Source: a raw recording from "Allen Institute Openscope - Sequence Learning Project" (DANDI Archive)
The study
Head-fixed mice on a running wheel passively watch three 2 s natural movie clips (A, B, C: greyscale close-ups of mice and their surroundings) while four visual cortical areas are imaged. Random-order sessions come before and after training on the fixed sequence A-B-C; the study asks whether cortical neurons come to predict it.

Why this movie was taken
One of many recordings, not chosen for its content. A random-order session, 30 min in, three training sessions on record. Awake male mouse 680787, 103 days, Cux2-CreERT2;Camk2a-tTA;Ai93; two-photon imaging of V1, 267 µm deep. GCaMP6f in upper-layer excitatory neurons brightens when a cell fires. Left: fluorescence; right: same field as dF/F against each pixel's median in this clip, 0% black to +36% white, so steady brightness is hidden. Speckle is noise. Four raw frames averaged, about 0.42 s per frame, 0 to 59.26 s; 1.2 µm pixels; motion-corrected by the authors. Onsets (s): grey -1.2; A 0.8, 2.8, 4.8, 8.8, 14.8, 20.8, 30.8, 32.8, 38.8, 50.8, 54.8, 56.9; B 10.8, 18.8, 28.8, 34.8, 42.8, 44.8; C 6.8, 12.8, 16.8, 22.8, 24.8, 26.8, 36.8, 46.8, 48.8, 58.9; grey 40.8, 52.8. Running speed 0 to 1 cm/s.

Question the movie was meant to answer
Which cells, if any, change in brightness, when, and does this relate to the clips or grey screen?

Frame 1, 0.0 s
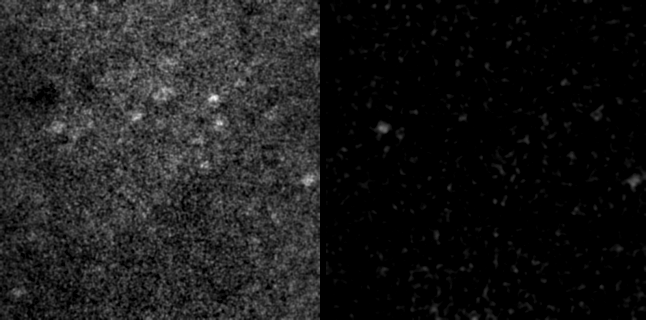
The tissue is primary visual cortex of an awake, nearly stationary mouse, 267 µm down among layer 2/3 excitatory neurons. These cells combine thalamocortical drive relayed largely through layer 4 with recurrent, inhibitory and feedback input, and in other recordings they fire sparsely, each preferring particular image features. Spikes open voltage-gated calcium channels; the calcium binds GCaMP6f, which brightens within about a tenth of a second and fades over several tenths or longer, so each 0.42 s frame reports recent firing rather than single spikes. The clips will test which cells are driven by A, B or C, and whether any respond to grey. In random order, a repeatable response would suggest visual tuning, while its absence would leave spontaneous firing likely.

The screen has been grey for 1.2 s, and the population is mostly quiet. Two soma-sized spots, one on the left of the field and one at the right edge, stand above their medians, so these neurons are probably active now, from spontaneous firing or calcium lingering after an earlier response. Several other cells, including the brightest soma, are bright in raw fluorescence yet nearly absent in dF/F: their glow is baseline, perhaps from high indicator expression or sustained calcium. The close-up shows no convincing active cell.

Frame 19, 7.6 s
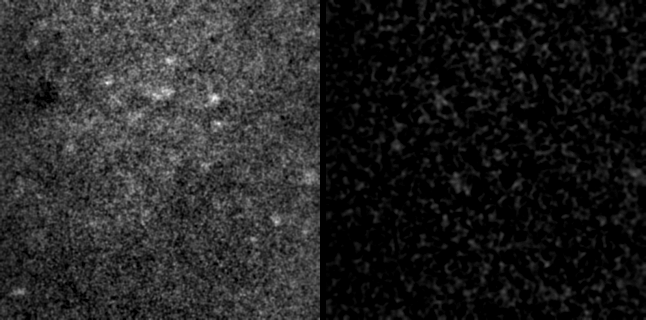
A small, shifting set of neurons fires after the grey screen gives way to A. At 0.8 s, as the first A begins, four somata rise at once: one at upper left, two at lower left and one toward the right edge. They are still visible but mostly weaker at 1.3 s, and nearly gone by 1.7 s, as expected if brief firing stops and calcium is cleared. The rise at the switch could be a response to contrast returning after grey.

The right-hand neuron rises again at 2.9 s and 5.0 s, 0.1 to 0.2 s into the second and third As. Three rises in three As make it a candidate for drive around A's onset, although chance firing is not excluded.

During the second A, a cell below centre is weakly active at 3.8 s. A soma to its left then flares at 4.2 s, 1.4 s into the clip, by about 30% and for a single frame, the strongest transient so far. A fainter pair in the upper field follows at 4.6 s.

The first C evokes one brief response: the right-edge cell that was active during grey rises by almost 20% at 7.1 s, 0.3 s in, and fades by 7.6 s. The faint field-wide lift could be neuropil activity or residual brain movement.

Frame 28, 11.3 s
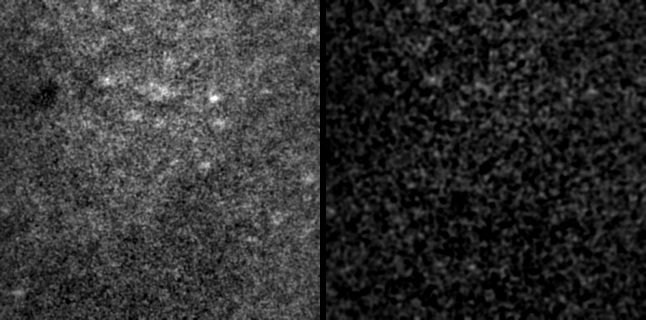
The population stays sparse: as C gives way to the fourth A, one neuron just above centre is the clearest to fire. It stands out at 10.1 s, 1.3 s into the clip, and is nearly gone by 10.9 s, consistent with a brief burst followed by calcium clearance. The same position rose by a similar amount at 4.6 s, 1.8 s into the second A, so a feature in the later half of A might have driven it, but two modest events cannot exclude spontaneous firing. No bright transient returns in the right-hand neuron from 8.8 to 9.2 s, around this A's onset, so the case for reliable early-A drive weakens.

At 11.3 s, half a second into the first B, several upper-field spots, including a baseline-bright soma at upper left, rise weakly over a raised background; these are at best tentative B responses.

That background falls late in C (8.4 to 8.8 s), then rises by 10.1 s, dips and rises again. Shared synaptic input to the neuropil could do this, but so could slight axial brain movement, making it weak evidence for clip tuning.

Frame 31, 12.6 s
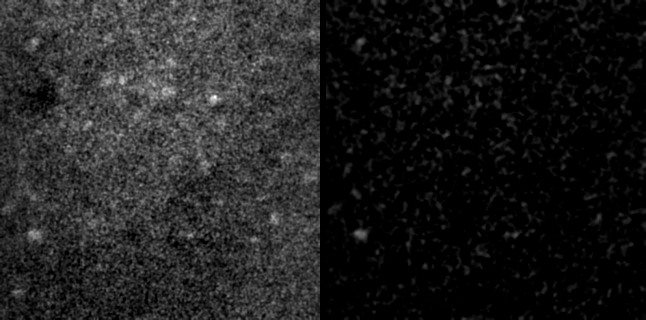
Two pairs of cells brighten in turn during B, and both probably reflect brief firing. About 1 s into the clip (11.8 s), two small spots low in the field rise and are gone by 12.2 s, consistent with very brief firing. The tentative upper-field responses also fade, giving little support for sustained B drive.

At 12.6 s, 1.8 s into B, a lower-left soma stands out sharply, with a weaker one at upper left. A burst late in B could do this, and one event cannot show tuning. The neuropil lift collapses in the same frame and the dark, probably vascular, gap at left looks broader, so slight movement remains possible. However, the steadily bright somata keep their usual contrast as a group, and no sideways shift is detectable, which favours firing over cells being carried into focus.

The same two positions rose together at 0.8 s, as the first A began. Their return late in B argues against tuning to A alone and hints that the pair share an input.

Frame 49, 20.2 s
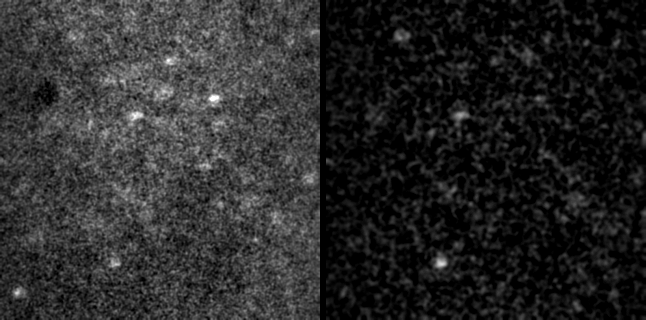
Several neurons now fire strongly, one after another, giving the clearest somatic calcium transients so far. The lower-left soma from late B doubles its signal by 13.0 s, just after C begins, with the upper-left one beside it in time, and fades by 13.9 s. The bottom-left corner cell is already raised at 15.1 s, as A begins, peaks by 16.4 s and fades slowly through the following C and into B, so its glow during C is probably lingering calcium. Another lower-left cell joins it at 16.0 s.

The right-edge cell saturates at 17.2 s, 0.4 s into C, with thin processes lit around it that are probably dendrites; by 17.7 s these are lost and its soma declines over about 1.5 s. Such a pattern needs intense firing, not tissue movement. It also rose 0.3 s into the first C, but not in the second, so it is an early-C candidate with two responses in three Cs. An upper-central cell rises at 18.9 s, just as C switches to B, peaks at 19.3 s and is nearly gone by 19.8 s; its onset is too close to the switch to be assigned to either clip.

At 20.2 s, 1.4 s into B, three other cells brighten moderately over a field-wide lift that could be neuropil activity or a slight axial shift.

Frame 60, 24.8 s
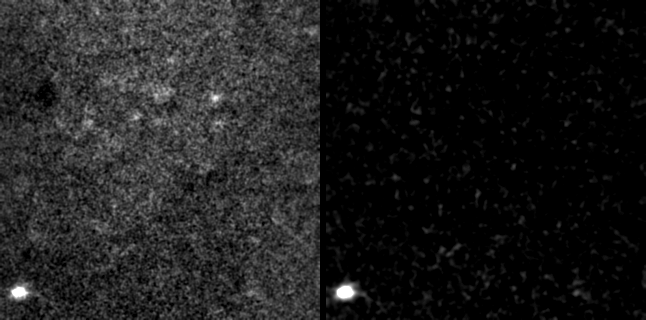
Small groups of neurons keep firing in turn as B gives way to A and then C, and A now recruits several cells at once. The cells raised in late B are near quiet by 21.0 s. At 21.9 s, 1.1 s into A, three spots below and left of centre flare together. They lie about 20 to 25 µm apart, so they are probably neighbouring somata rather than one cell with its processes, and are almost gone by 22.7 s. An upper-right cell rises with them, and signal at or beside it persists into C. At 22.3 s, 1.5 s into A, the brightest baseline soma, right of centre in the upper field, rises by nearly 30% with a few weaker cells, then fades by 23.5 s.

In C, the lower-left soma that fired at 13.0 s saturates at 23.5 s, 0.7 s into the clip, and is already fading as the bottom-left corner cell rises at 24.0 s. The corner cell saturates by 24.4 s and alone remains at 24.8 s, as the next C begins. Its rise began before that onset, so the new clip did not start it, and its earlier transient peaked in A, which weakens simple tuning to one clip. Baseline-bright cells dim slightly at 24.8 s, so a small axial shift is possible, but the staged rise favours real firing.

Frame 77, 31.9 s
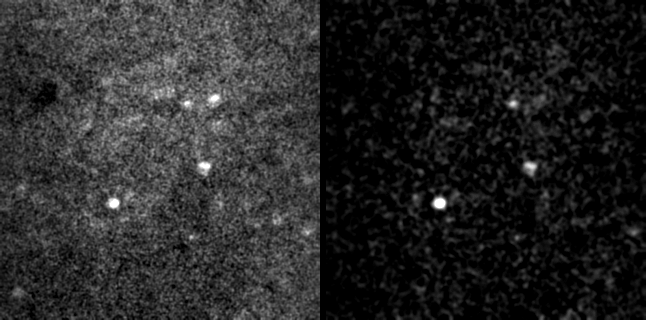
The corner neuron winds down while new cells fire across the switch from B to A. It stays saturated to about 26.5 s, then declines through the next C, to roughly half its peak by 28.2 s. GCaMP6f usually fades faster after a single burst, so this neuron probably kept firing for over 2 s before its calcium was cleared. Its decline through that C argues against reliable C drive. A different cell near the right edge rises by about 26% at 27.7 s, 0.9 s into C, and fades within a second.

In B, the lower-left soma that fired in late B and in an earlier C rises again, by more than 20%, at 29.0 s and 29.8 s, making it a modest B candidate. At 30.7 s, as B ends, a cell right of centre and one below centre are faintly raised. The one right of centre peaks at 31.1 s, 0.3 s into A, but its rise began before A.

At 31.9 s, 1.1 s into A, a soma below and left of centre saturates, with a weaker one above centre. The first matches one of the three positions that flared 1.1 s into the previous A, making it a candidate for mid-A drive. Its sharp, isolated rise favours firing over tissue movement.

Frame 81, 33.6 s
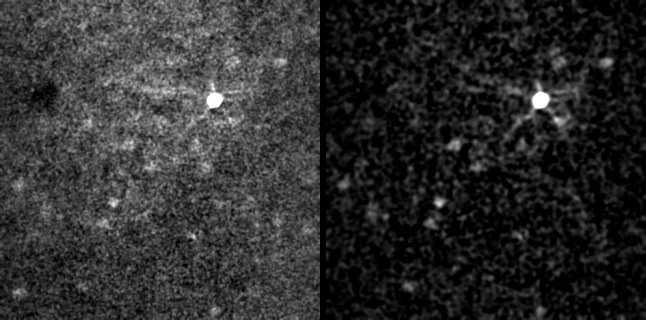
A neuron right of centre in the upper field now fires what is probably an intense burst, enough to fill its dendrites with calcium. This baseline-bright cell is only weakly raised late in one A, rises by about 24% 0.4 s into the next (33.2 s), and by 33.6 s its soma saturates the dF/F scale while several thin processes light up around it. These are probably dendrites lying in the imaging plane, where back-propagating spikes open calcium channels. The radiating pattern and staged rise argue against tissue movement. It fired 1.5 s into the A at 20.8 s, but barely in the preceding A, so any A drive is unreliable in strength and timing.

The soma below and left of centre stays saturated to 32.8 s, then falls to about half by 33.6 s without clearing. An upper-right cell and a small spot below centre flare together late in the first A (32.4 s); the upper-right cell drops within a frame, the other more gradually. At 33.2 s, a soma just left of centre and one at the bottom of the field also rise, so the new A begins with several cells already active.

Neither tuning nor prediction is shown yet; the mid-A candidate still needs testing later in this A.

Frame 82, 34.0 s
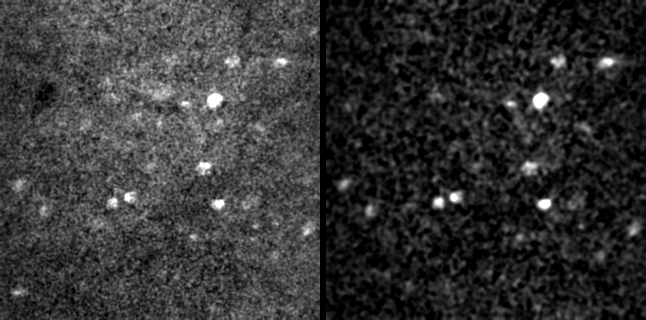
About 1.2 s into A, a scattered group of neurons brightens together while the strongly active cell loses its dendritic signal. Its soma still saturates the dF/F scale, so whether firing has stopped is unclear. Thin dendrites can clear calcium faster than a soma because of their high surface-to-volume ratio; the right-edge neuron lost its processes equally fast at 17.7 s while its soma stayed bright.

A soma below and right of centre rises from near its median to a strong signal; another above it and two at upper right also strengthen. Below and left of centre, one already raised soma brightens and a neighbour appears. Both match positions that flared 1.1 s into the A at 20.8 s, and the first also saturated 1.1 s into the A at 30.8 s. Their return at the same phase in a third A supports mid-A drive.

Such synchrony could reflect shared visual input or a spontaneous population event. Overall fluorescence is at one of its highest levels here, as expected if neuropil is active too. The steadily bright somata keep full contrast and no sideways shift is detectable, so movement is not a likely cause of the group's rise.

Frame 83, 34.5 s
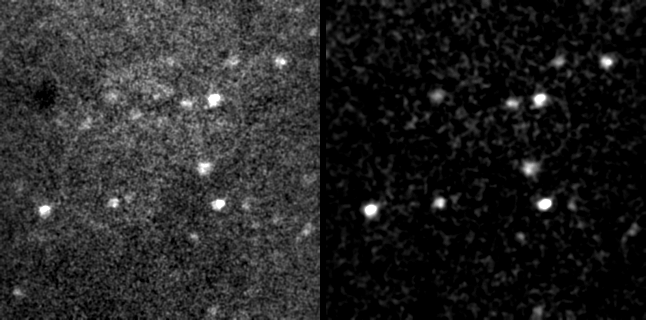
The active group partly turns over late in A (1.7 s in). A lower-left soma, faintly raised at 34.0 s, now gives one of the largest somatic signals so far and saturates dF/F, and an upper-left cell rises weakly. Meanwhile, one of the pair below and left of centre nearly vanishes while its neighbour stays strong, so the two are separate cells with different time courses.

The field-wide background falls and the vascular gap broadens in the same frame, as at 12.6 s, but different cells are involved. This lower-left soma lies about 35 µm from the one that fired then, and the upper-left cells differ too. The steadily bright somata again keep their contrast. A recurring tissue shift therefore does not explain both moments, and sequential firing late in A is the simpler reading.

The somata right of centre, below and right of centre and at upper right stay raised through this change, supporting real, recent firing in them. The dendrite-bearing cell's soma shrinks slightly but remains saturated, with at most a faint process beside it, so its calcium is still high.

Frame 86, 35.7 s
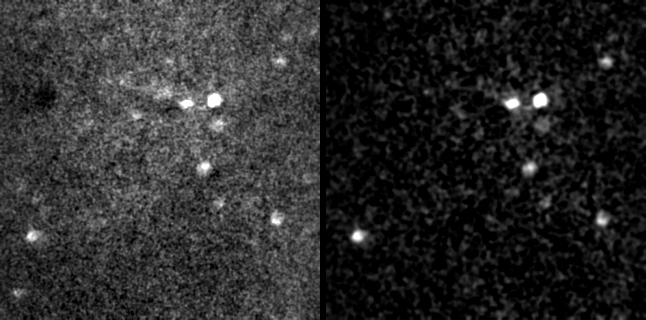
The active set turns over as A gives way to B, with some neurons clearing calcium while others start firing. The saturated soma below and right of centre fades over successive frames to about a third of its peak by 35.7 s, consistent with a finished burst. The lower-left soma from late A fades faster. The second soma of the pair below and left of centre returns briefly at 34.9 s, so it fired more than once. The soma right of centre also peaks then, only 0.1 s into B, but it was already raised in A, so B probably did not start its activity. An upper-right soma peaks slightly later, at 35.3 s, after being active through late A.

By 35.7 s, 0.9 s into B, a different lower-left soma and one at lower right have risen from faint signals at 35.3 s. The lower-left one is the cell that rose about 1 s into the previous B and late in the first, so its B candidacy strengthens, although it also fired in a C. The dendrite-bearing cell and its left neighbour dip together at 34.9 s, then rise strongly, probably from renewed firing, although brief axial movement could explain the shared dip. The dendrite-bearing cell's activity spans both clips, arguing against simple A tuning.

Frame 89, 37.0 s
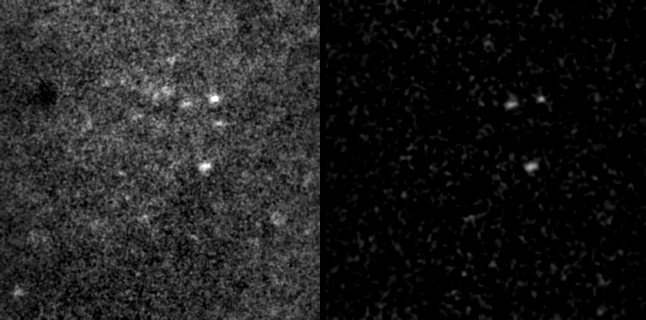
The population quiets through late B as most of the recent bursts end and their calcium is cleared. The dendrite-bearing cell falls out of saturation by 36.1 s and keeps fading, while its left neighbour declines more slowly. Its soma is still bright in raw fluorescence at 37.0 s, but most of that is now baseline.

The two candidate B responders, at lower left and lower right, drop sharply within one frame and are close to their medians by 36.6 s. If B drove them, it did so briefly, about 0.9 s in; the next B, at 42.8 s, can test this.

The soma right of centre behaves differently: it holds steady, then brightens at 36.6 s, probably from further spikes. A weak spot below centre appears in the same frame and is gone by 37.0 s.

At 37.0 s, only 0.2 s into C, the remaining cells and the background dim together. Reduced neuropil activity or a slight axial shift could contribute, so this is not evidence that C suppresses firing.

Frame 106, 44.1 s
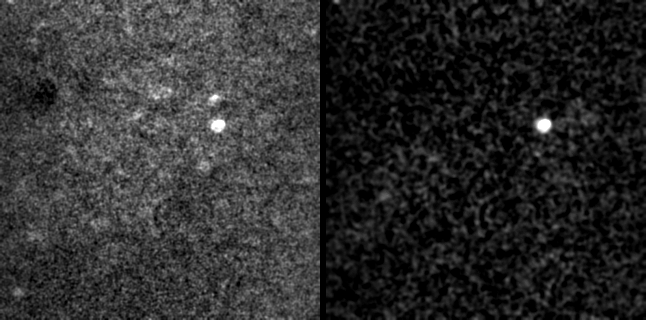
The network turns over during A, quiets under the grey screen, then produces one strong burst in B. The dendrite-bearing cell rises modestly again 1.4 s into C (38.2 s). The soma right of centre, back near its median by then, saturates 0.7 s into A and stays strong at 40.3 s. At 40.3 s, 1.5 s into A, three other somata join it, at upper right, at lower left and below and right of centre. All three were active 1.2 to 1.7 s into the A at 32.8 s, at the same positions, so this partial return of a group at the same phase supports mid-to-late-A drive. The cell right of centre was also active in B. The pair below and left of centre gives only weak support, with brief signals at or beside it from 39.1 to 39.9 s.

By 0.8 s into grey, almost all are near their medians, consistent with reduced visual drive, though similar lulls occurred during clips. One upper-field cell rises weakly at 42.0 s.

In B, the baseline-bright soma just below the dendrite-bearing cell is strong at 43.7 s and saturates by 44.1 s, probably from intense firing. It rose weakly at the same phase in the two previous Bs (29.8 and 35.7 s). At 43.7 s, 0.9 s in, the lower-left B candidate rises only faintly and the lower-right one not at all.

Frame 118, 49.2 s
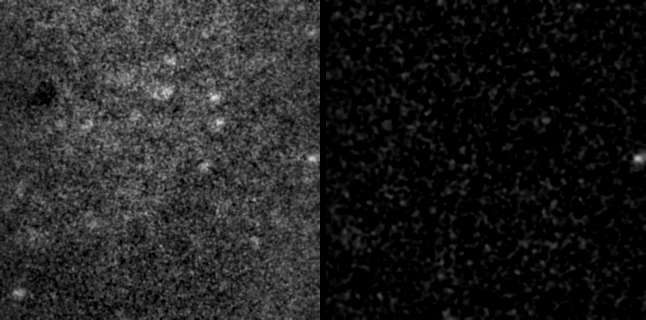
The strongly active neuron near the dendrite-bearing cell sustains its activity across two consecutive Bs, then falls quiet during C. Its signal shrinks slightly 0.2 s into the second B (45.0 s), saturates again by 45.4 s and is still saturated at 47.5 s, 0.7 s into C. Such prolonged calcium suggests repeated bursts. By 48.3 s it has fallen to less than half, as expected once firing stops and GCaMP6f signal decays. Strong signals in two Bs and weak ones at the same phase in the two before make it a B candidate, though its activity outlasts B.

The second B also recruits a group. The lower-left soma that is the earlier B candidate saturates at 45.8 s, 1.0 s in. It has now risen in five of six Bs, four times 0.9 to 1.0 s in, against one strong burst in C, which makes it the best B candidate so far. Several other cells rise with it, including one right of centre and one at the right edge. The lower-right candidate peaks only at 46.7 s, beside a brief low-field spot, so its timing matches less well. An upper-left soma flares alone at 47.1 s, 0.3 s into C.

By 49.2 s, early in the second C, only the right-edge cell is clearly raised, fading from 48.8 s; its activity during B argues against simple C tuning.

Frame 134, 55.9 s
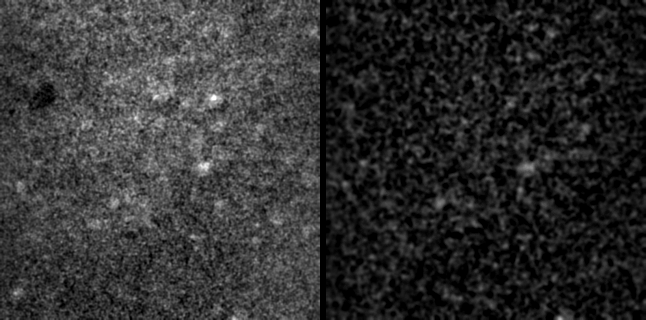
Different neurons take turns firing from C through A and grey into the next A. The right-edge cell dims by 49.6 s, then brightens again early in A (50.9 to 51.3 s), suggesting a second burst, although slight movement at the field's edge could mimic this. Activity in both clips argues against simple tuning.

At 52.1 s, 1.3 s into A, a soma low and right of centre saturates, with a weaker one just left of centre. The first is the cell that fired 1.2 and 1.5 s into the As at 32.8 and 38.8 s, so it has now fired at a similar phase in three As running, which makes it a strong A candidate. Its compact, intense rise favours firing over movement. Both cells are close to their medians 1 s into grey.

A low-field cell begins to rise at 53.8 s, peaks strongly at 54.2 s, 1.4 s into grey, and is fading by 54.6 s. Grey therefore does not silence the population as the earlier lull might suggest. The same position flared in an earlier A and B, so spontaneous firing is likelier than a specific grey response.

At 55.9 s, 1.1 s into A, a soma just right of centre and a fainter spot below and left of centre rise. The latter matches the mid-A candidate and weakly supports it, but a field-wide lift, from neuropil or axial movement, limits confidence.

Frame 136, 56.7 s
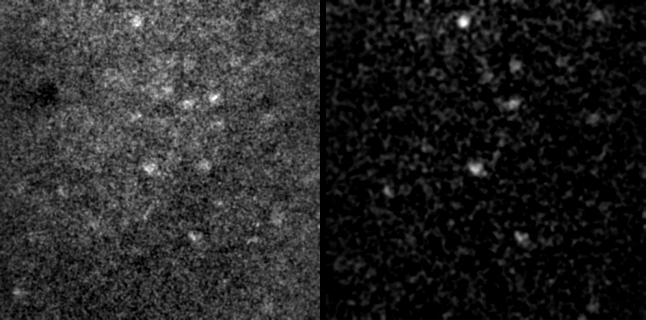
A group of neurons fires together 1.5 s into A, then mostly winds down before the clip ends. At 56.3 s, a soma just left of centre and one in the upper middle, beside the baseline-bright dendrite-bearing cell, saturate dF/F; two smaller spots below centre and one at upper right rise with them. They were only weakly raised or near their medians a frame earlier, so they probably received a shared burst of excitation, whether visual or spontaneous. The group is not wholly new. One of the two spots below centre is the soma low and right of centre that fired mid-clip in the three previous As, now active in a fourth. The soma just left of centre fired with it in the last of those. The soma right of centre and the mid-A candidate's faint spot are not clearly strengthened, so the latter's signal is again weak and brief.

By 56.7 s, the two strongest cells have dimmed and the smaller spots have weakened or vanished, while a soma near the top flares. Calcium clearance after brief firing fits this. The background falls simultaneously, but the steadily bright somata do not blur, so movement is not needed to explain the decay. The A starting at 56.9 s can test whether this late-A group recurs.

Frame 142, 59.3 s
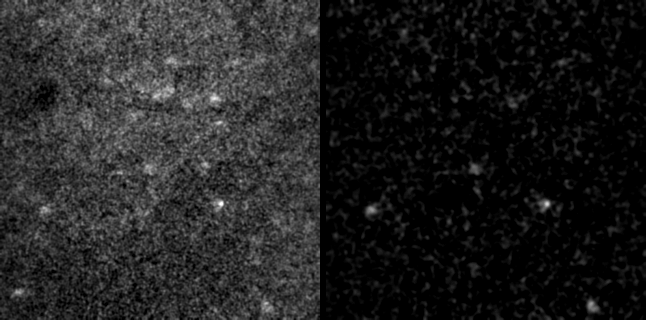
A partly overlapping group of neurons fires again in this A, after the previous burst has largely cleared by 57.6 s. At 58.0 s, 1.1 s into the clip, the soma just left of centre and the upper-middle one flare again, joined by the one below and right of centre, still weakly raised from 57.2 s. By 58.4 s the upper-middle cell fades, while a lower-left soma and an upper-right cell with faint nearby spots peak. All are dimmer by 58.8 s, before C begins, and keep fading 0.4 s into it, probably as firing stops and calcium is cleared.

This return supports mid-to-late-A drive, though about 0.4 s earlier for the first two. The soma below and right of centre has now fired 1.1 to 1.5 s into each of the last five As, with little more than weak signals in other clips, making it the best A candidate. The lower-left soma has fired strongly at 1.5 to 1.7 s in three of those five. Upper-right signals come from several different cells, so they do not form one consistent response. Neither the first soma nor the lower-left one fired clearly in the seven earlier As. Responsiveness may have changed, or a spontaneous ensemble may have overlapped A by chance, and nothing here demonstrates sequence prediction.

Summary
Layer 2/3 excitatory neurons of V1 combine visual drive with recurrent, inhibitory and feedback input. Their spikes admit calcium, which GCaMP6f reports for several tenths of a second or longer. Throughout, activity was sparse and changing, as elsewhere in awake mouse V1, where a median of about 1.5% of cells responded to each natural image (PMC7018721). The bottom-left corner, right-edge and upper-central neurons flared in turn (16.4, 17.2 and 19.3 s), and the corner cell stayed saturated from 24.4 to 26.5 s. From about 20 s, groups of cells fired together in the second half of most As. The busiest period came in consecutive As: one soma saturated with its dendrites at 33.6 s, a scattered group joined it at 34.0 s, and the active set turned over into B. Activity fell by 37.0 s and again under grey (about 41.6 s). A soma just below the dendrite-bearing cell then stayed strongly active across two Bs and into C (43.7 to 47.9 s). Overlapping groups fired in the last two As (56.3 and 58.0 s). Steadily bright somata kept their contrast through most of these events, so axial shifts are at most a minor cause.

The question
Partly yes. Individual cells clearly fire, and their timing relates to the clips. Between 0.9 and 1.9 s into a clip, about six or seven cells were active on average in A or B, but two in C; after 20 s, A reached about ten. The best A candidate, below and right of centre, fired 1.1 to 1.5 s into each of the last five As (34.0, 40.3, 52.1, 56.3 and 58.0 s), and a lower-left soma in three (34.5, 40.3 and 58.4 s). Another lower-left soma rose in five of six Bs, usually 0.9 to 1.0 s in, but also once strongly in C. No consistent C cell emerged; the right-edge cell responded in two early Cs only. Grey brought a lull at about 41.6 s, yet a low-field cell peaked at 54.2 s. The case is not closed: the A cells were silent or weak in the first seven As, many cells were compared, and A filled about 40% of the movie. In two other sessions of this mouse, a week before and after and while running, the matched positions showed no such A or B preference. Prediction cannot be judged here.

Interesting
1. Two neurons' thin processes brightened with their somata, at the right edge at 17.2 s and in the upper field at 33.6 s, and were nearly lost one frame later while the somata stayed bright. Back-propagating spikes or local dendritic spikes could do this. I am fairly confident of the dendritic calcium, but not of its cause. Faster imaging of soma and dendrites across several planes would test it.

2. The neuron just below the dendrite-bearing cell stayed bright for about 4 s across B, B and C. Repeated bursts, through recurrent excitation or a change in internal state, could outlast clip boundaries. The long signal is clear; its cause is a guess. Spike inference from full-rate data, with pupil tracking and many repeats, would help.

3. Somata below and right of centre and at lower left fired together, at the same positions, in the As of 34.0, 40.3 and 58.4 s, suggesting a recurring co-active group. Confidence in the recurrence is fairly high, in its cause low: shared A input or a spontaneous ensemble could do it, and its late appearance might reflect changing responsiveness. Many more repeats, pupil tracking and comparison with time-shuffled activity would separate these.

